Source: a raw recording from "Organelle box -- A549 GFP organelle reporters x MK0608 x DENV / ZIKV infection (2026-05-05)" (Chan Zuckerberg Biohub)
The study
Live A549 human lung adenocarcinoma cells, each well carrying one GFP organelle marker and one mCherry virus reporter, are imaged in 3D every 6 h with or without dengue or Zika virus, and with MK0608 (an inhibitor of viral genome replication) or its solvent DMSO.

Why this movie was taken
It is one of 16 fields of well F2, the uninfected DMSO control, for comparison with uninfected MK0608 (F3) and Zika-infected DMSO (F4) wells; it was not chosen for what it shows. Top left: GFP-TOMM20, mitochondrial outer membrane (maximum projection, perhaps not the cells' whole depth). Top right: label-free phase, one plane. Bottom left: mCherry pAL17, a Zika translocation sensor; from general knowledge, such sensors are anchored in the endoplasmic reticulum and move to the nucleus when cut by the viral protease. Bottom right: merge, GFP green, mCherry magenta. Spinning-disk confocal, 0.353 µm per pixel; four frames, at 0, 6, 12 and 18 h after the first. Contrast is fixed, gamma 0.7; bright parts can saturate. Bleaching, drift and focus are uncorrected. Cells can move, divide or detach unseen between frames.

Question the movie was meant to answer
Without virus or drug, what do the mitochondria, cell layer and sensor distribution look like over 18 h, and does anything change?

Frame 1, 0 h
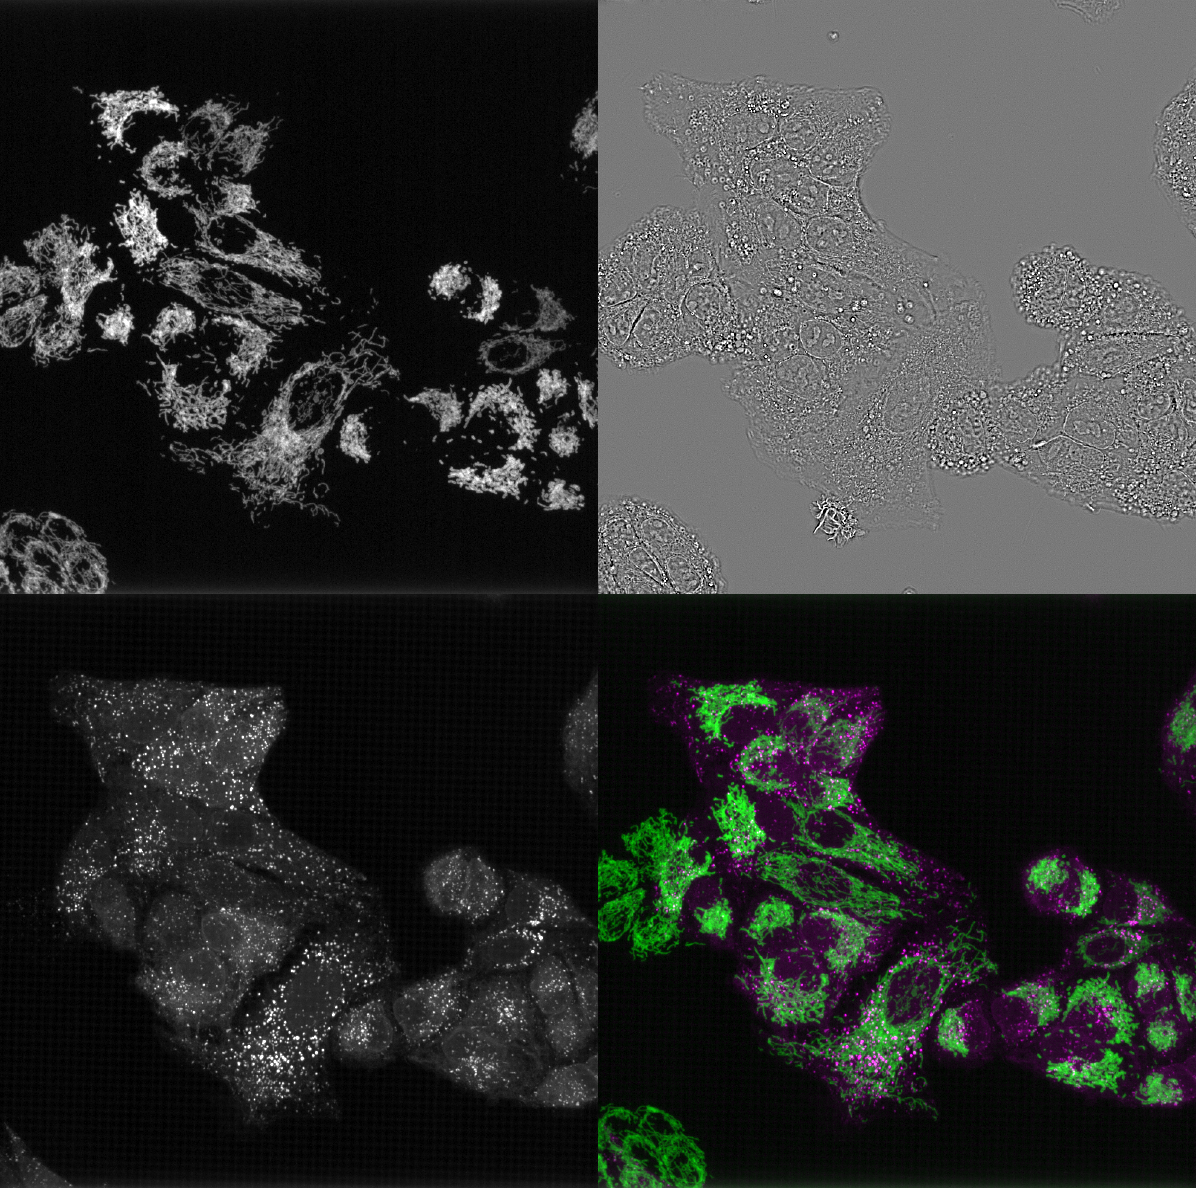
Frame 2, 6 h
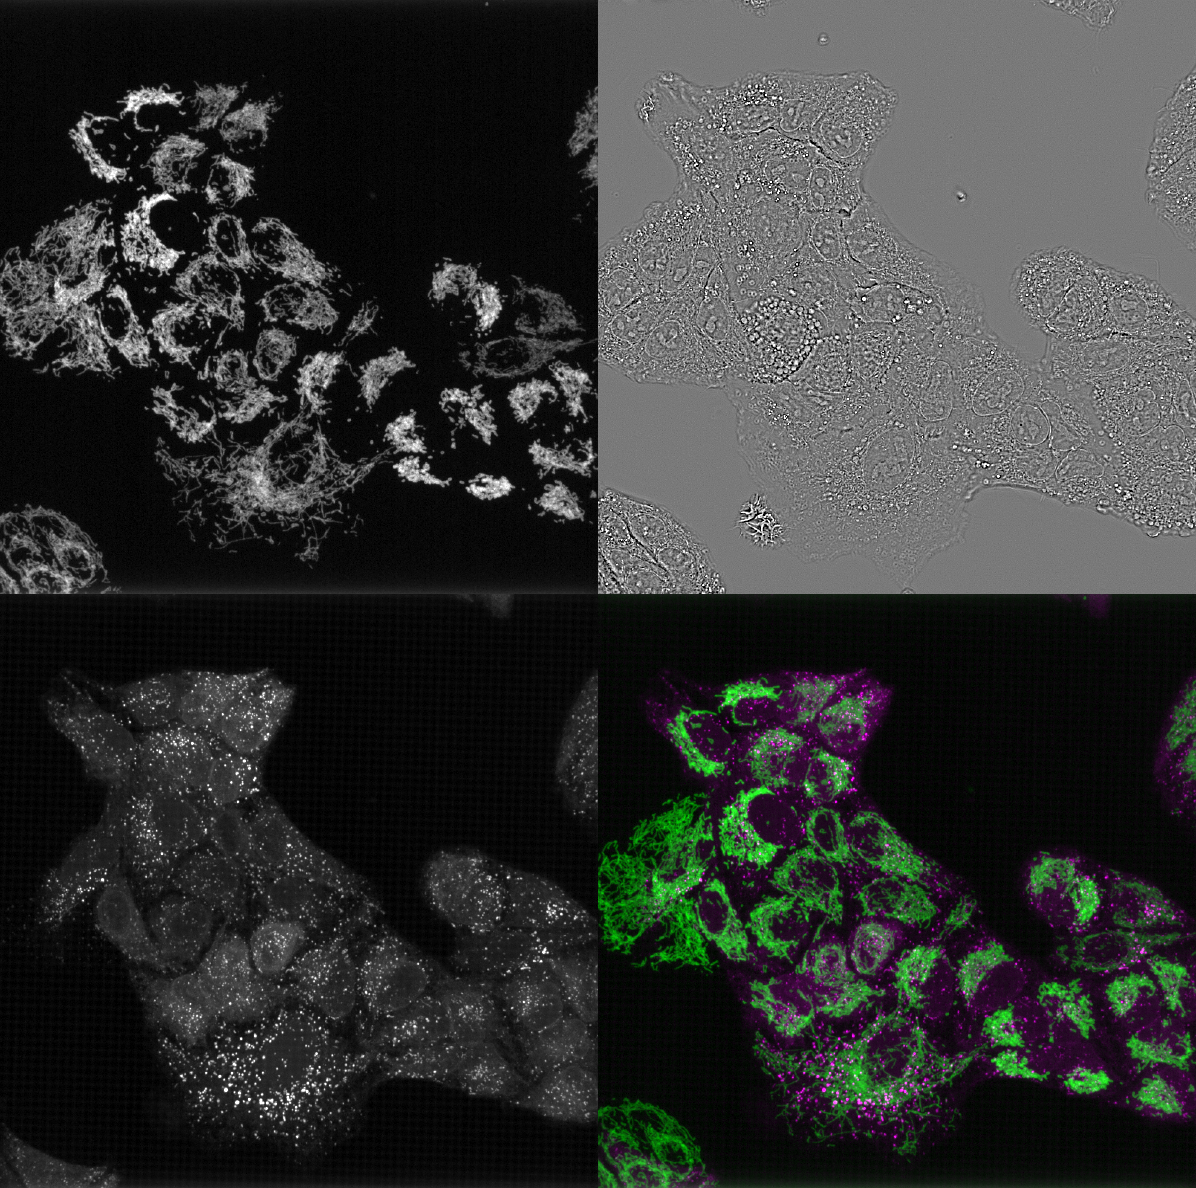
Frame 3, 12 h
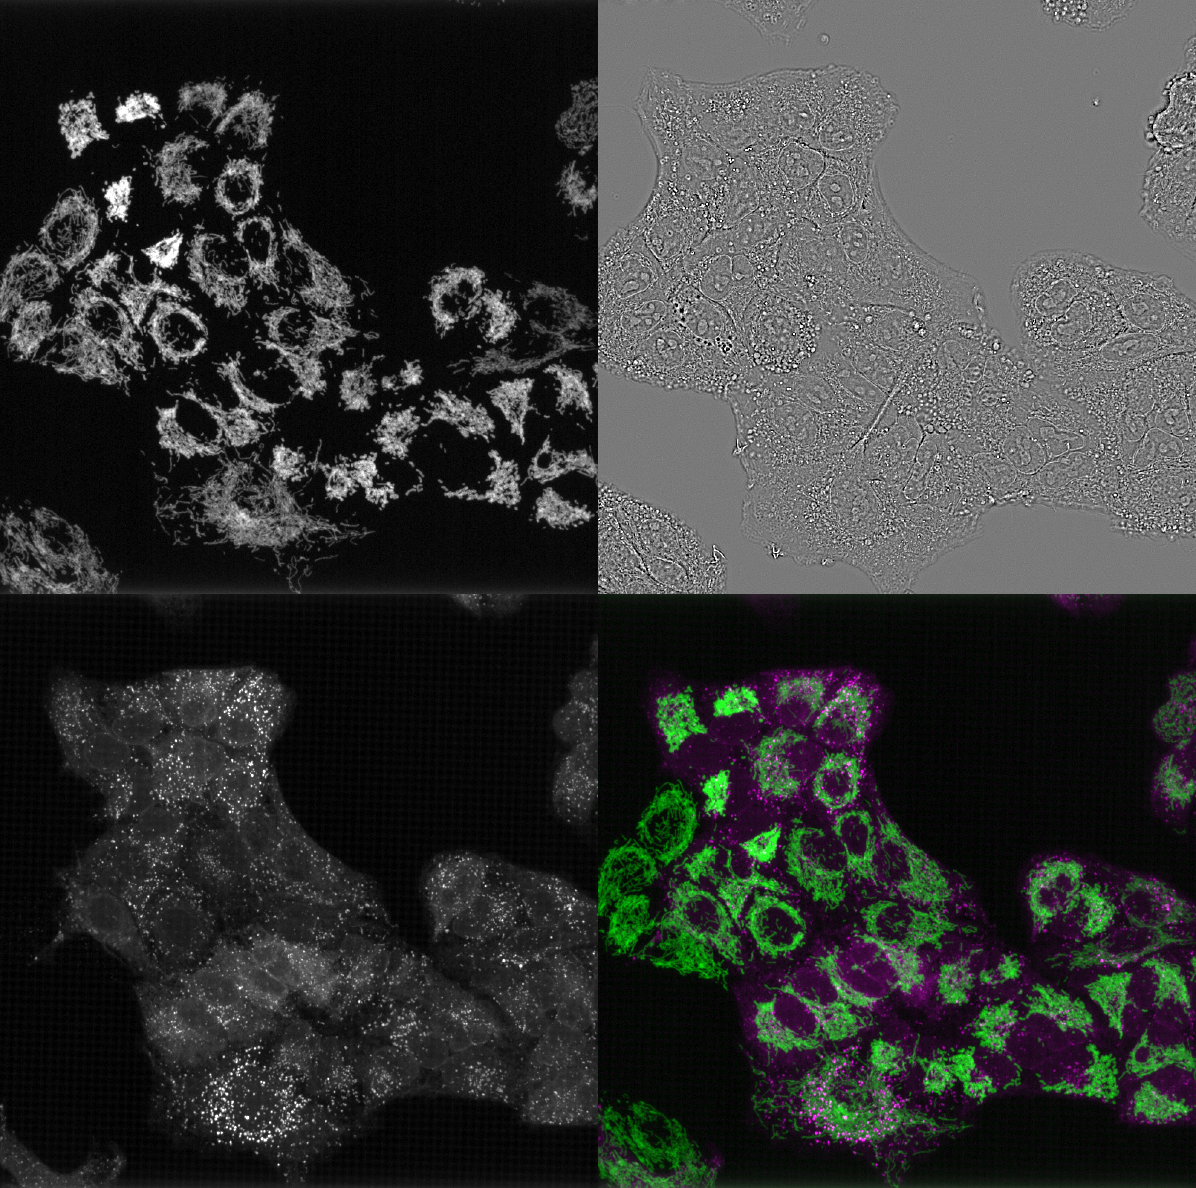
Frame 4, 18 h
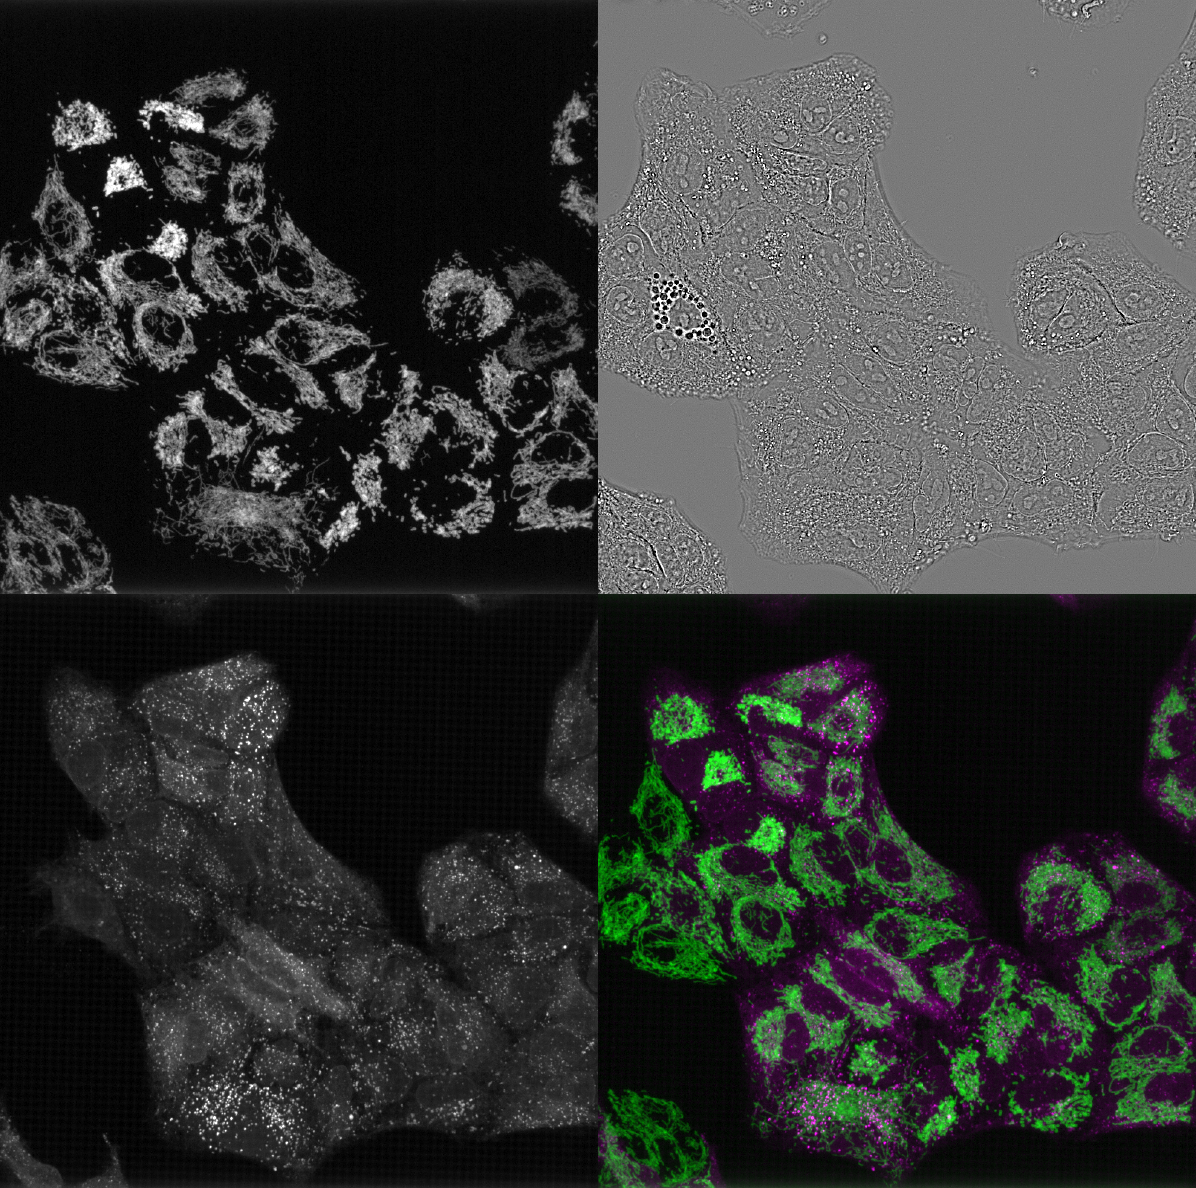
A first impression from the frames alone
One uninfected cell fills with large perinuclear vacuoles while its mitochondrial ring fragments. Seen: no dark vesicles at 6 h, small ones at 12 h when the mitochondria still form a filamentous ring, and a crowded collar of vesicles up to about 2 µm at 18 h, when the ring is in short pieces. Immediate neighbours lack them. The order (vesicles first, fragmentation later) suggests, but cannot prove at 6 h sampling, that endomembrane swelling precedes the mitochondrial change. Known: A549 cells carry mutant KRAS, and Ras signalling can drive macropinocytosis and, when extreme, methuosis-like vacuolation. They can also make lamellar bodies. Inference: a sporadic macropinosome or endolysosome swelling is the leading guess, with lamellar bodies or lipid droplets as alternatives. It matters because vacuolation can be read as a viral cytopathic effect, yet this well has neither virus nor drug.

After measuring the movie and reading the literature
A few undrugged cancer cells fill with vacuoles
In the uninfected, drug-free control well, one lung-cancer cell grew a collar of about 40 fluid-looking bubbles around its nucleus between 6 and 18 hours; similar cells were seen in 3 of 5 other films opened, but the claim that bubbles lead to broken-up mitochondria was not borne out.

Two tests the interpretation needs could not be run: a focus series, and a fluid, lysosome or lipid marker. What follows is what single-plane phase and projected fluorescence show.

In this uninfected DMSO field one cell, of the order of 40 by eye, changes. At 6 h its cytoplasm is ordinary; at 12 h some ten dark round vesicles lie beside the nucleus; at 18 h about forty encircle it. Counted with a stricter threshold, its box holds 0, 0, 9 and 37 spots; no other box in the field exceeds 4. A looser threshold gives 46 at 18 h against at most 7 elsewhere, but 12 h is then barely distinct (13 against 10). Median diameter, 1.4 then 1.7 µm, changes by less than a pixel.

A comparable cell, or in F2_4 an adjoining pair of nuclei, appears at 18 h in 3 of 5 other movies: F2_4, F2_9 and F3_11, not F2_3 or the Zika field F4_11. F3_11 repeats the build-up, 1, 10 and 38 spots. Milder clusters also occur. Virus and MK-0608 are not needed, and 2 of 4 cells show no sensor.

Seen: the vesicles are dark where nucleoli are bright, and lack TOMM20 or sensor rims. Inferred: they are watery, swollen endolysosomes or macropinosomes. Untested: compartment and cause, including imaging stress, medium and DMSO. The sensor-puncta fall (11.3 to 2.9 per 100 µm², field density flat) is one cell; 8% of tiles fell as much, and a neighbour's region fell too.

The order 'vesicles, then fragmentation' is not supported. Network size falls already from 6 to 12 h, and 12 to 18 h is down, down, flat and up at four thresholds. F2_4 keeps long filaments, and F2_9 is less fragmented after than before.

Could processing produce it? TOMM20 is a maximum projection of uncertain depth: vacuoles displacing mitochondria, or neighbours overlapping, could create or hide breaks. The vacuoles are in one phase plane, so plane choice could alter their number, though not easily create the collar, since the nucleus stays sharp. Phase reconstruction can reverse sign out of focus. Six-hour sampling hides the order of events.

The record does not mention this. The nearest paper opened, PMC5342458, already says vacuolization in cultured cells can be spontaneous; drug-induced vacuolation of A549 is well described. What remains is a small counted example: a caution that vacuolated cells here are not by themselves evidence of viral damage.

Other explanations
1. Lipid droplets or lamellar bodies, about 12%. Against: opposite sign to dense granules. For: sign can invert out of focus, and the test that decides (lipid dye) cannot be run.
2. Dilated ER (paraptosis-like), about 8%. Against: mCherry flat across vacuoles, 35.2-36.7; blur and projection weaken this.
3. Swollen mitochondria, about 2%. Against: no TOMM20 rim, signal low at centres at 18 h.
4. Focus change revealing vacuoles that already existed, about 8%. Against: sharp nucleus, repeated growth in F3_11. For: one plane only; F2_9's disappearing spots.
Cause, separate from identity: imaging stress, ageing medium or DMSO against intrinsic variation cannot be separated; no unimaged or DMSO-free well was available. Vacuolation mainly at 18 h in 4 fields fits a culture or imaging effect as well as chance.
KRAS-driven methuosis: untested and unsupported; no rupture or giant vacuoles seen, and 18 h may be too early.
Projection, averaging, excerpting: see the report; it could create the mitochondrial part, not the vacuoles.

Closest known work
Nearest opened: PMC5342458 (passages), a review stating that vacuolization of animal cells in culture develops spontaneously or after inducers and can be transient or irreversible. Same: the phenomenon, including spontaneous onset. Left as new: only a counted time course in individual uninfected A549 cells, within this dataset.
PMC10720203 (opened, passages): nutlin-3a causes vacuoles in A549 and H460; label-free holotomography shows small vacuoles merging into huge ones and rupture (time-lapse in H460), dextran-positive, LysoTracker-negative. Differs: drug, giant vacuoles, death.
PMC9267113 (opened, passages): Jaspine B vacuolation and methuosis in A549. Differs: drug-induced; no rare vehicle-treated vacuolated cells in the passages read.
PMC6249643 (opened, passages): label-free viral cytopathic effects against uninfected cells; no vacuole passage found.
PMC10803372, PMC11171791 (abstracts only): PIKfyve loss swells endolysosomes; inhibitor- or gene-driven.
The literature search was brief and limited to open papers.

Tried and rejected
Dark-spot counts alone as a field-wide cell counter: rejected, since dying cells score too (F4_11 at 12 h, 32 spots near x 559, y 43). Two F4_11 crops (a check, first strip) were centred on the wrong place; corrected in a check. The 12 h object at the main movie's right edge is a rounded, blebbing cell, not a vacuolated one. Area-based diameters in a check include background texture; half-depth sizes used. Rise in total mCherry puncta (3082 to 3553) is not a valid control: cell-covered area grew 0.58 to 0.67; density is flat. One-threshold fragmentation score: four thresholds disagreed.

